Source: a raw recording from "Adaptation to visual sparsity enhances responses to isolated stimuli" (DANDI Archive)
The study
The authors use two-photon imaging of genetically targeted motion-vision neurons in the optic lobe of living, head-fixed fruit flies viewing light and dark patterns. They ask whether and how these neurons adapt to stimulus sparsity, that is, whether contrast changes are rare and isolated or dense. The optic lobe is built of repeating columns serving neighbouring points of the visual field, with ON (brightening) and OFF (darkening) pathways.

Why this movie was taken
It is one of many recordings across cell types, not chosen for what it shows. Mi1 neurons (ON-pathway medulla cells) express GCaMP6f (UAS-GC6f, R19F01; brighter = more calcium) in a female Drosophila, 2-7 days old. One plane, excitation 930 nm. Top: fluorescence. Bottom: difference from each pixel's median in this clip (grey none, white brighter, black dimmer). The clip covers about one minute from 13.5 min into a 15 min recording; 195 frames, each averaging 4 raw frames, about 0.31 s apart (assuming 13 frames/s; the file also carries a conflicting rate of 3). Background subtracted and smoothed; no added motion or bleaching correction. Speckle is photon noise; paired black and white edges may be tissue motion; faint stripes may be stray stimulus light. Stimulus identity, stimulus times and scale are not recorded; the picture may be rotated or mirrored.

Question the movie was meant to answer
Does calcium in Mi1 neurons change during visual stimulation, and where, when and in which direction?

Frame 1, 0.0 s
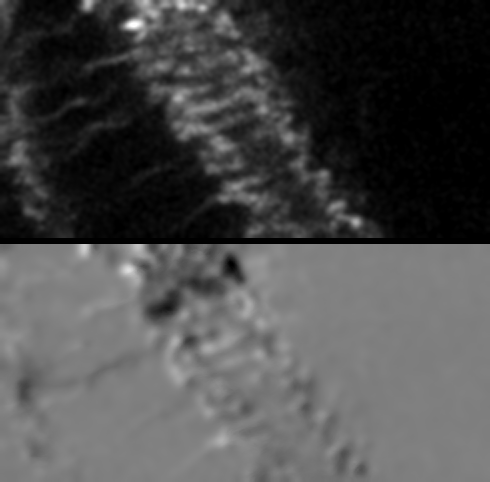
Mi1 neurons are columnar interneurons of the fly medulla, roughly one per column, so each reports on one point of visual space. From other work, L1 delivers sign-inverted luminance input mainly in outer layers M1 and M5, and Mi1 depolarizes to brightening. It then passes this ON signal through cholinergic output in M9/M10, notably to T4 motion detectors. The experiment asks whether these responses depend on how sparse or dense contrast changes are; GCaMP6f reports calcium in each neurite.

The anatomy fits that plan. The ladder-like band probably holds the M1 and M5 arbors along its two edges, joined by parallel neurites. Thin axons leave the presumed M5 edge and cross to a separate strip, probably the M9/M10 terminals.

Calcium is uneven across columns now. Near one end of the band, one aligned set of patches from the M1 edge to the M5 edge is well below its clip median, as expected if a single Mi1 column is low throughout. A second cell seems dim along its axon into its inner terminal. A neighbouring M5-edge arbor is above median, while finer light-dark mottling could be tissue shift. One frame cannot link these differences to a stimulus or show adaptation.

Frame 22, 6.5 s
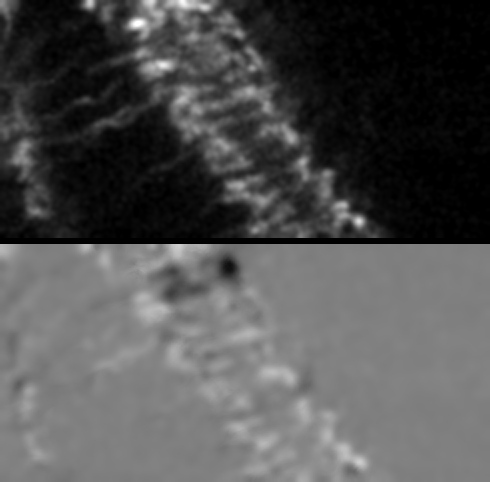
Mi1 calcium appears to end this interval higher across much of the array, as expected if many columns receive brightening together, although the stimulus is unknown. The clearest local rise is in one arbor at the presumed M5 edge, which was below its median for most of the interval and is now well above it. The axon that was dim at the start is brighter near the band, so that cell's calcium may have recovered. Its inner terminal is less clear because light and dark patches lie side by side.

The rise is not steady: the arbor and axon partly brighten near 2 s, fade, then brighten again from about 5.5 s. This could be repeated ON drive, but tissue shifts in the same period could also bring neurites in and out of the plane.

One M1-edge patch stays low throughout. Because the M5-edge signal rose without it, my earlier reading of one uniformly low Mi1 column is weakened; these patches may belong to different cells.

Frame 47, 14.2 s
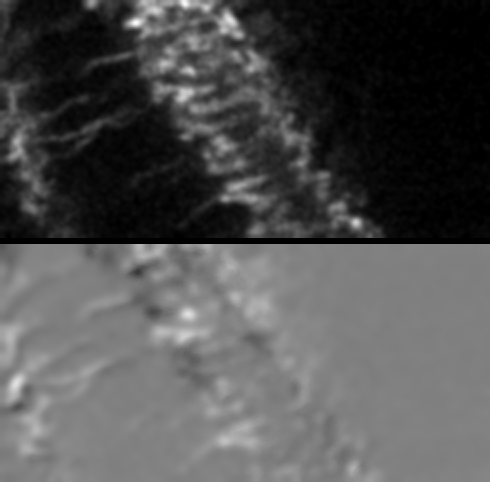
Mi1 calcium probably fluctuates together across the outer arbors until about 12 s, before the fly's brain moves and the imaging plane cuts a different set of neurites. Between 6.5 and 7.1 s arbors at both edges dim by about a fifth while the band barely shifts. They brighten together within one frame at 8.6 s, and dip and recover once more around 9.5 to 10.2 s. Shared loss and return of ON drive could do this, although the rise at 8.6 s comes with some displacement.

The low near-end M1-edge patch recovers gradually, from about 60% of its median at 7.4 s to over 90% by 12.9 s. That recovery precedes the main movement, so a slow calcium gain or slow drift explains it better than a sudden change of plane.

Near 12.9 s, light and dark edges pair along neurites throughout the band, and between 13.2 and 13.8 s the axons and inner strip jump together. By 14.2 s the M5-edge arbor, raised until then, has fallen below its median, its neighbouring axon no longer clearly reaches the band, and another axon leaves farther along. Independent ON responses could not easily rearrange so many neurites together. Muscle activity is a likely cause, though the fly's behaviour is not shown.

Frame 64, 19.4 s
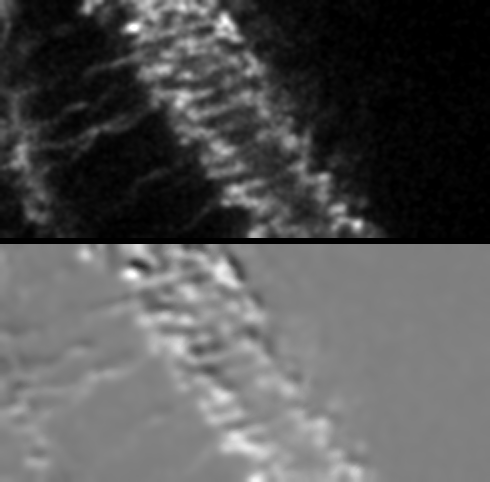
Mi1 columns across the array gain calcium together at 15.7 s, and the group toward the far end keeps it. Between 15.4 and 15.7 s the outer arbors brighten within one frame by about 20% of their median on average, with little displacement and no matching gain in the inner terminals. One far M1-edge arbor rises most, by about 60%. By 16.0 s the near-end and middle columns have largely faded, while far arbors at both edges stay well above median and the farthest M1-edge arbors climb until about 17.2 s. A calcium rise fits this better than motion. Neighbouring Mi1 cells view neighbouring points, so brightening that lasts longest in one part of the visual field is a plausible cause; no stimulus time confirms it.

Tissue movement then complicates the picture. At 17.5 s the band is displaced toward its M1 side, and by 17.8 s the far signal has dropped. Near 18.2 s the axons and inner strip return from their displaced position. By 19.4 s the band is displaced toward M5, so much of the strong light-dark contrast is motion, although the average signal of the band also rises. The inner terminals still show no matching rise, but those of the active columns may lie outside the view.

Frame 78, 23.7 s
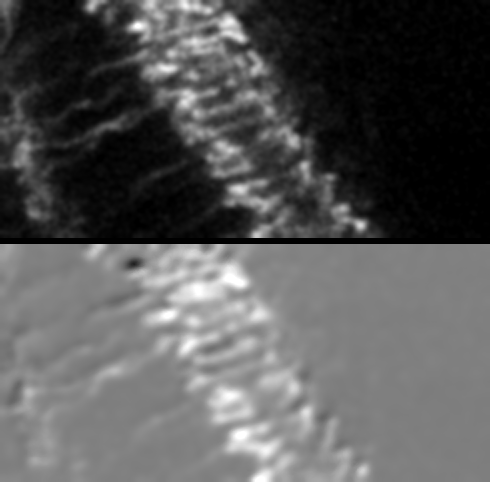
Mi1 calcium is probably raised in many columns by the end of this interval, although brain movement still shapes much of the picture. Arbors at both edges and the connecting neurites brighten together between 20.0 and 20.3 s, when the band lies near its median position, and much of the array stays above median afterwards with few dark partners at 21.5 s. The near-end M1-edge arbor climbs to about a third above its median by 23 s and keeps that signal through displacement in either direction, which favours local calcium there. The M1-edge arbors that led the far-end rise near 16 s do not hold theirs: they come back to within about 10% of median by 22 to 23 s, while far M5-edge arbors stay 30 to 60% above. The raised group has therefore changed.

The brain shifts toward M5 again near 22.2 s, then toward M1 by 23.1 s. From then to 23.7 s, arbors and connecting neurites brighten modestly across the band. Widespread ON drive could cause this, but a better-centred plane is an equally good explanation. The axons and inner terminals change only weakly, with paired edges at some terminals, so a matching output-layer rise is not clear.

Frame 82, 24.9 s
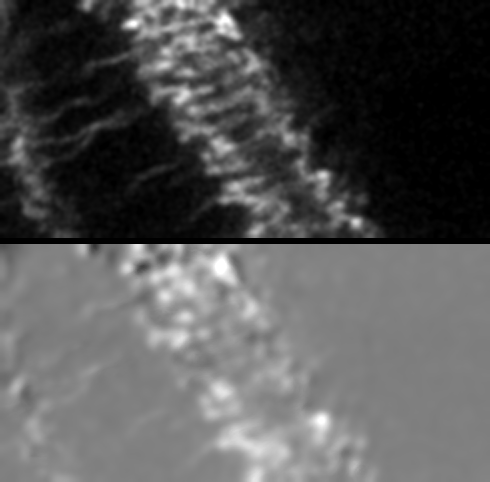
Calcium across the Mi1 array stays broadly raised until about 24.3 s, then eases and remains high mainly in some columns. By 24.0 s the band is back near its median position, yet arbors in both layers keep nearly all of their signal. Lateral displacement alone therefore does not explain the elevation, and calcium is the better explanation for much of it, although a change in depth is not excluded.

Between 24.3 and 24.6 s the arbors and connecting neurites fade slightly, and those midway along the band come to within roughly 10 to 15% of median. GCaMP6f decay after shared ON drive could look like this. The M5-edge arbors on either side of that middle stretch and the near-end M1-edge arbor remain about 25 to 45% above median, perhaps because those columns view a brighter region.

By 24.9 s another M1-edge arbor, farther along the band, brightens abruptly. The band has just moved toward M5 again and light-dark mottling returns, so tissue entering the plane could explain this single-frame rise. The inner terminals show mostly paired edges, with no clear output-layer response.

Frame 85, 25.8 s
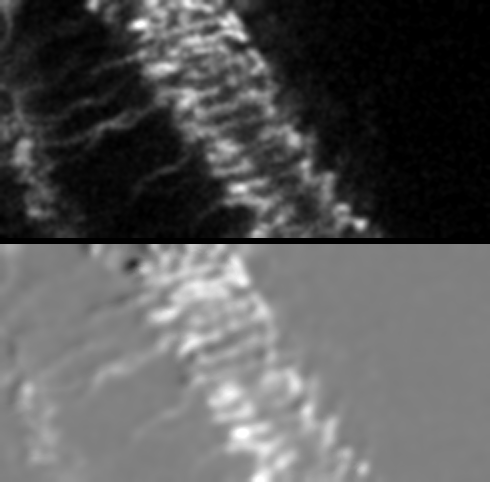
Calcium stays raised in the same groups of Mi1 columns and probably rises across the array at the end, although a brain movement comes at the same time. At 25.2 s the M5-edge arbors on either side of the middle stretch, and the near-end M1-edge arbor, remain above median as the middle lies close to it. They keep their signal after the tissue moves, which favours sustained local calcium, perhaps from columns viewing a brighter region.

Between 25.2 and 25.5 s the band jumps toward its M1 side, and connecting neurites, arbors and axons rise together. The rise continues to 25.8 s, when the band moves little farther. A better-centred plane could produce the first step. A shared ON response is at least as good an explanation, because gains outweigh dark partners and the array kept its signal at 24.0 s after an earlier M1-ward shift had reversed. The inner terminals gain only weakly, with no clear output-layer response.

The abrupt M1-edge rise at 24.9 s has largely faded by 25.2 s, as a brief tissue shift would predict; a brief calcium event in that cell is not excluded.

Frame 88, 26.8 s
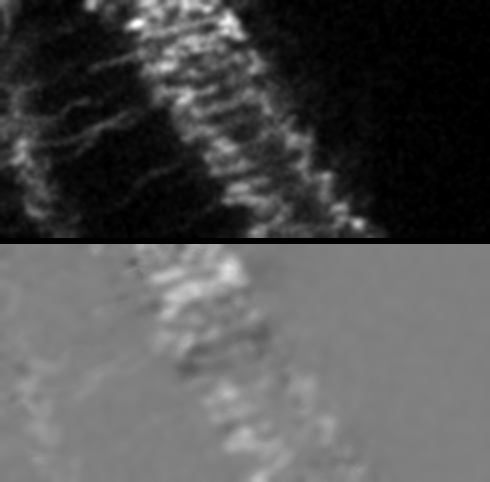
Calcium probably falls across much of the Mi1 array, leaving a more uneven pattern between columns. The largest drop comes between 25.8 and 26.2 s, when arbors, connecting neurites and axons dim together while the band moves only slightly back from its M1-ward position. By 26.5 s the band is again as far toward M1 as it was at 25.5 s, yet its arbors are about a tenth dimmer, so lateral position does not set the brightness. A shared decay after ON drive fits this time scale for GCaMP6f. A shift in depth could still dim everything at once.

Midway along the band, neighbouring neurites fall about 10% below median from the M5 edge to the M1 edge, clearest at 26.8 s. These columns may be losing excitation or seeing darkening, though the tissue also shifts slightly between 26.5 and 26.8 s. On one side, the near-end M1-edge arbor and nearby neurites stay well above median, supporting sustained local calcium. On the other side, the far M5-edge arbors fade but remain raised. The inner terminals stay only weakly elevated, with no distinct output-layer response.

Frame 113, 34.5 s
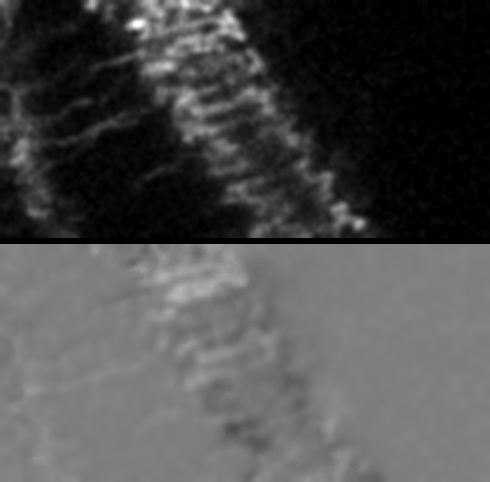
Mi1 cells across the array share a series of brief calcium rises, each with a fast onset and a slower decay, while the far columns slowly lose signal. After a low at 27.7 s, arbors at both edges and the neurites between them brighten together at 28.0, 28.6, 30.8 and 32.6 s. Each time they gain roughly 15 to 30% of median within 0.3 to 0.6 s, and the longer gaps let the signal sink over 1 to 2 s to troughs at 30.5 and 32.0 s, deepest in the far M1-edge arbors. The first three rises come with little displacement and no matching gain in the inner terminals, so shared ON drive followed by decay fits better than motion. In other work, Mi1 calcium answers a light flash with a fast transient that relaxes to a plateau (PMC13211874). The rise at 32.6 s coincides with a jump of the band, so its size is less certain.

The middle columns recover at 28.0 s, so their dip was temporary. The far M5-edge arbors, clearly above median at 28.9 s, lie about 10% below it by 34.5 s together with M1-edge arbors roughly aligned with them. This could be weaker ON drive or darkening there, or a change in depth. The near-end columns stay above median throughout but fade toward it. The inner terminals drift toward median.

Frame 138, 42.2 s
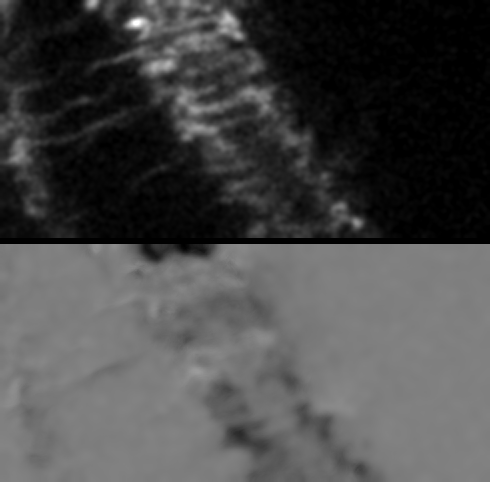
Mi1 cells share three more brief calcium rises and then settle to a lower level, most strongly in the far columns. At 35.7, 37.5 and 38.8 s arbors at both edges and the neurites between them gain together within 0.3 to 0.9 s, with little displacement, and fade again within about 1 s. Between these pulses the far columns sink well below median while the near-end columns stay above it; the deep far-end low at 36.6 to 36.9 s is such a trough, because most far arbors regain or pass their median by 38.8 s. Repeated ON drive shared by the whole array, with decay between, fits this sequence.

From 39.7 s no further pulse of that size appears. The far arbors then stay at roughly 60 to 90% of median through 42.2 s, and the near-end M1-edge arbor falls from about a third above median at 38.8 s to slightly below it. Loss of ON drive or darkening could cause this, but axons and inner terminals also lose about 5 to 15%, so a drift in depth may contribute.

Neurites at the near-end limit of the view darken from 39.7 s as the tissue shifts toward that border. They may simply have slid out of view. The inner terminals show no pulse matching those in the outer arbors.

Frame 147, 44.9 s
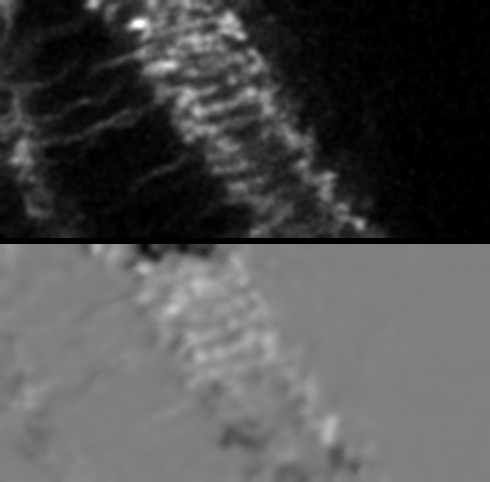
Mi1 calcium rises together across the array at the end of this interval, interrupting the long low phase. Through 44.3 s the far columns stay low along both edges, deepening to roughly 35 to 55% of median by 43 s, while the band shifts slightly near 42.5 and 43.7 s. Their persistence through movement strengthens the case for reduced ON drive or darkening there. The middle and near-end arbors meanwhile lie somewhat below or near median.

Between 44.3 and 44.9 s arbors and connecting neurites brighten in both layers throughout the band, by about 30% of median on average. Near-end and middle columns end slightly above median and most far arbors regain much of what they had lost. Shared brightening could drive this within GCaMP6f's rise time, in keeping with the earlier pulses. The band moves little, and the inner terminals and axons hardly change, so a depth shift is a weaker explanation.

The near-end limit of the view stays dark, but neurites there may have left the view. The inner terminals show no clear matching output-layer rise.

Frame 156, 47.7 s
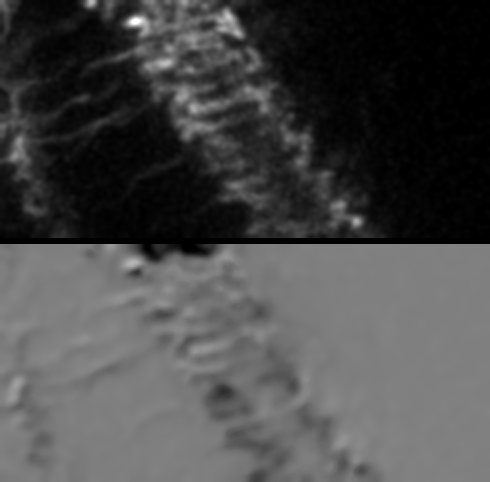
Mi1 cells in the far columns give a local calcium response that grows into a weaker rise across the array. The rise at 44.9 s was brief: by 45.5 s the far columns lie well below median again along both edges, while near-end and middle columns return to about median.

Between 46.2 and 46.8 s, one far M1-edge arbor and roughly aligned M5-edge arbors brighten together, with signal between them, while near-end columns do not change. By 47.1 s that M1 arbor is about 60% above median, M1-edge arbors farther along have jumped to about 40% above, and the near-end and middle columns have gained a little. By 47.4 s the signal is fading, longest in the M1-edge arbors, and by 47.7 s nearly all are low. Displacement is small and dark partners are few, so ON drive fits better than motion. The response reaches the farther columns about 0.3 s after the first, as a bright feature crossing neighbouring points of visual space could produce, though the stimulus is unknown.

The inner terminals show mostly paired edges, with no matching output response.

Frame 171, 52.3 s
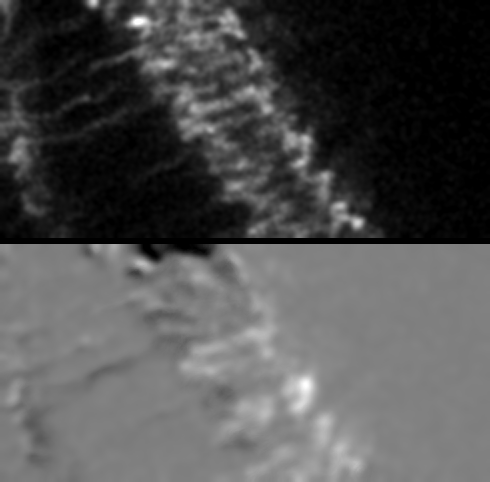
Mi1 cells in the far columns gain calcium one neighbouring group after another, between two rises shared by much of the array. At 48.6 s arbors brighten in both layers throughout the band, by about 40% of median within 0.6 s, and by 49.2 s they are low again. The inner terminals do not follow, so shared ON drive fits better than a depth shift.

By 49.8 s the farthest M1-edge arbors are deeply low. Between 49.8 and 50.2 s one M1-edge arbor beside them jumps to about 40% above median, with weaker signal extending toward M5, while the band hardly moves. By 51.1 s the next M1-edge arbor toward the far end has risen to about 30% above median as the first eases. The farthest arbors remain low and the near-end columns dim slightly. This ordered step from column to column is difficult to produce by motion. Since neighbouring Mi1 cells view neighbouring points, a bright feature moving across visual space could drive it.

Between 51.7 and 52.3 s the farthest arbors swing from below to above median, and middle neurites rise from M1 to M5 as most of the array gains. A slight M1-ward shift may add some signal. The inner terminals still show mostly paired edges.

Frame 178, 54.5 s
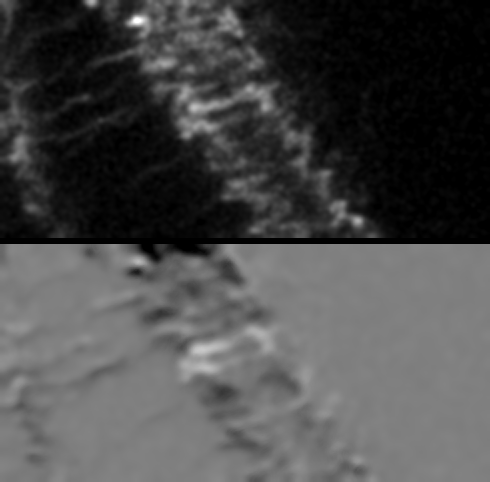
Mi1 calcium becomes concentrated in one or two middle columns as their neighbours on both sides lose it. The far M1-edge arbors that were high at 52.3 s fade by 52.9 s to between median and about 20% above it. At 53.5 s much of the array rises again, then fades by 54.2 s. The inner terminals and axons also brighten by about 10% at 53.5 s, so a change in depth probably adds to that pulse, and shared ON drive cannot be separated from it.

The middle neurites behave differently. They reach about 30% above median from M5 to M1 at 53.5 s and are still about 18% above at the M5 edge at 54.5 s, when the near-end and most far columns have fallen below median. The band moves little, so local ON drive that outlasts the shared pulse fits better than motion. In other work an inhibitory surround is described for several lamina and medulla neurons (PMC13211874), so the flanking loss could include lateral inhibition, but darkening there or simple decay would also do.

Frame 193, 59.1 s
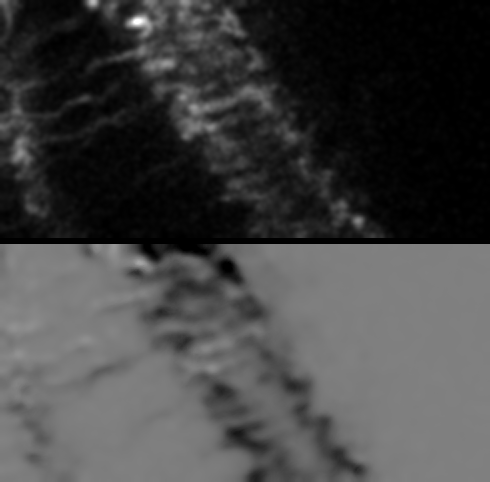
Mi1 cells across the array share two more calcium pulses, which last longest in the middle columns, and then drop together. The middle neurites have already returned to about median by 55.1 s, so their high signal at 54.5 s was decaying rather than sustained. At 55.4 s arbors in both layers brighten throughout the band within one frame, by about a third of median, with little displacement. The near-end columns fade within a second, whereas the middle M5-edge arbors stay about 20% above median until 56.3 s before falling somewhat below it at 57.5 s.

The second pulse starts at 57.8 s, again within one frame and in near-end, middle and far columns alike. At 58.5 s the middle columns and farthest M1-edge arbors are still clearly above median. By 59.1 s most arbors are low, the far and near-end M1-edge arbors at about half of median. Repeated shared ON drive with decay between, held longer in the middle columns, fits the sequence; the final drop could be loss of ON drive or darkening, with some contribution from depth.

Axons and inner terminals stay visible at 59.1 s and lose much less, which argues against uniform bleaching or loss of excitation light. The terminals show at most a few per cent change at either pulse.

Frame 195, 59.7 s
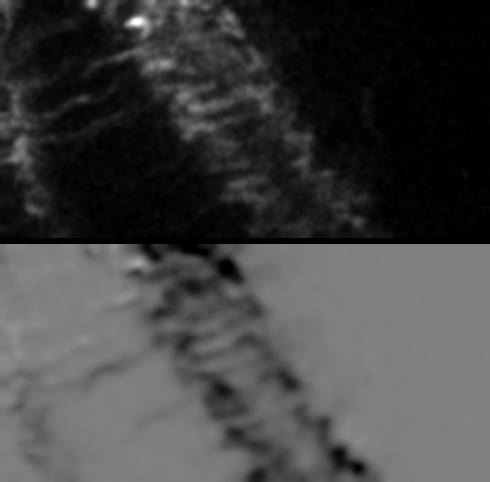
Mi1 calcium reaches its lowest level of the clip across most of the outer arbors, and the middle columns keep falling. Their arbors, roughly 10 to 35% below median at 59.1 s, lie about 25 to 40% below it by 59.7 s. GCaMP6f decay after the last pulse, with no new ON drive arriving, explains part of this. The array also falls below its previous troughs, so darkening or loss of tonic drive may add to it; in other work Mi1 calcium drops below rest when L1 inhibits it (PMC6079023).

The far columns bottom out at 59.4 s, at about 35 to 45% of median, so their drop at 59.1 s was not single-frame flicker. By 59.7 s some far arbors at both edges move partway back toward median, but the farthest M1-edge arbors remain deeply low. The tissue shifts slightly at the same time, so a local calcium recovery is uncertain.

The axons change little, and the inner terminals lie only about 15% below median, so the fall in the outer arbors still has no clear counterpart in the output layer. Without stimulus times, loss of ON drive and darkening cannot be separated, and adaptation to sparsity cannot be judged.

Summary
Mi1 cells collect ON input in outer medulla layers and, from other work, relay it to deeper terminals that drive T4. Layer names here are inferred from anatomy. In this clip, Mi1 outer arbors share repeated calcium pulses with fast onset and slower decay, with differences between groups of columns on top. The clearest shared rises come at 28.0, 28.6, 30.8, 32.6, 35.7, 37.5, 38.8, 44.9, 48.6, 52.3, 53.5, 55.4 and 57.8 s, mostly within 0.3 to 0.6 s. They appear at both edges of the band, smallest in near-end columns (about 10 to 25% of median) and largest in far ones (about 30 to 50%). Similar but weaker shared rises occur earlier, for example at 8.6, 15.7 and 20.3 s, where brain movement makes some harder to read. Local events stand out in the far columns: at 15.7 to 17.5 s, at 46.2 to 47.1 s, and at 50.2 to 52.3 s, when the rise steps from column to column toward the far end. The far columns are persistently low from 39.7 to 44.3 s, and most outer arbors reach their lowest level at 59.4 s. Slow signal rises to about 25 s and then declines. Simple bleaching cannot explain the rise, but depth drift may add to both.

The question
The movie answers partly. Mi1 calcium changes in both directions in the outer arbors and connecting neurites. Shared rises are the strongest evidence: most come with little displacement, without paired edges, and with little change in the inner terminals. The rises at 32.6 and 53.5 s are less certain, because tissue moved or terminals brightened too. Local rises are most convincing at 46.8 and 50.2 to 51.4 s, and in the middle columns at 54.5 s. Decreases are clearest as decay after each pulse, in the far columns from 39.7 to 44.3 s, and across most of the array at 59.1 to 59.7 s. A fast transient followed by decay resembles Mi1 responses to light onset in other work (PMC13211874), and other Mi1 recordings of this dataset show array-wide rises of similar form. Whether visual stimulation caused these events cannot be confirmed, because stimulus identity and times are missing. The movie therefore cannot show ON selectivity or adaptation to sparsity.

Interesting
1. Averaged over the pulses, outer arbors gain about 10 to 50% of median, axons about 5% and inner terminals about 1%, which is no more than chance. Another Mi1 recording of this dataset also shows much weaker change in the inner strip. Calcium handling may differ between compartments, the terminals may belong to other columns, or deeper signal may be diluted by background. Confidence in the difference is high, in its cause low. Sparse labelling with volumetric imaging of whole single cells would test this.

2. One M5-edge structure near the near end stays bright throughout and hardly changes at the pulses. It could be a cell with tonically high calcium, strong expression, or a damaged neurite. Its core reaches the display limit, so small changes may be hidden. A calcium-insensitive red marker would help.

3. In the far columns, local rises at 46.5 to 47.1 s and 50.2 to 52.3 s reach neighbouring M1-edge arbors in order, toward the far end. A bright feature crossing visual space would do this, but independent brightening at neighbouring points could look the same. Confidence is moderate for the order and low for the cause. Repeating the recording with logged stimulus position would separate these.

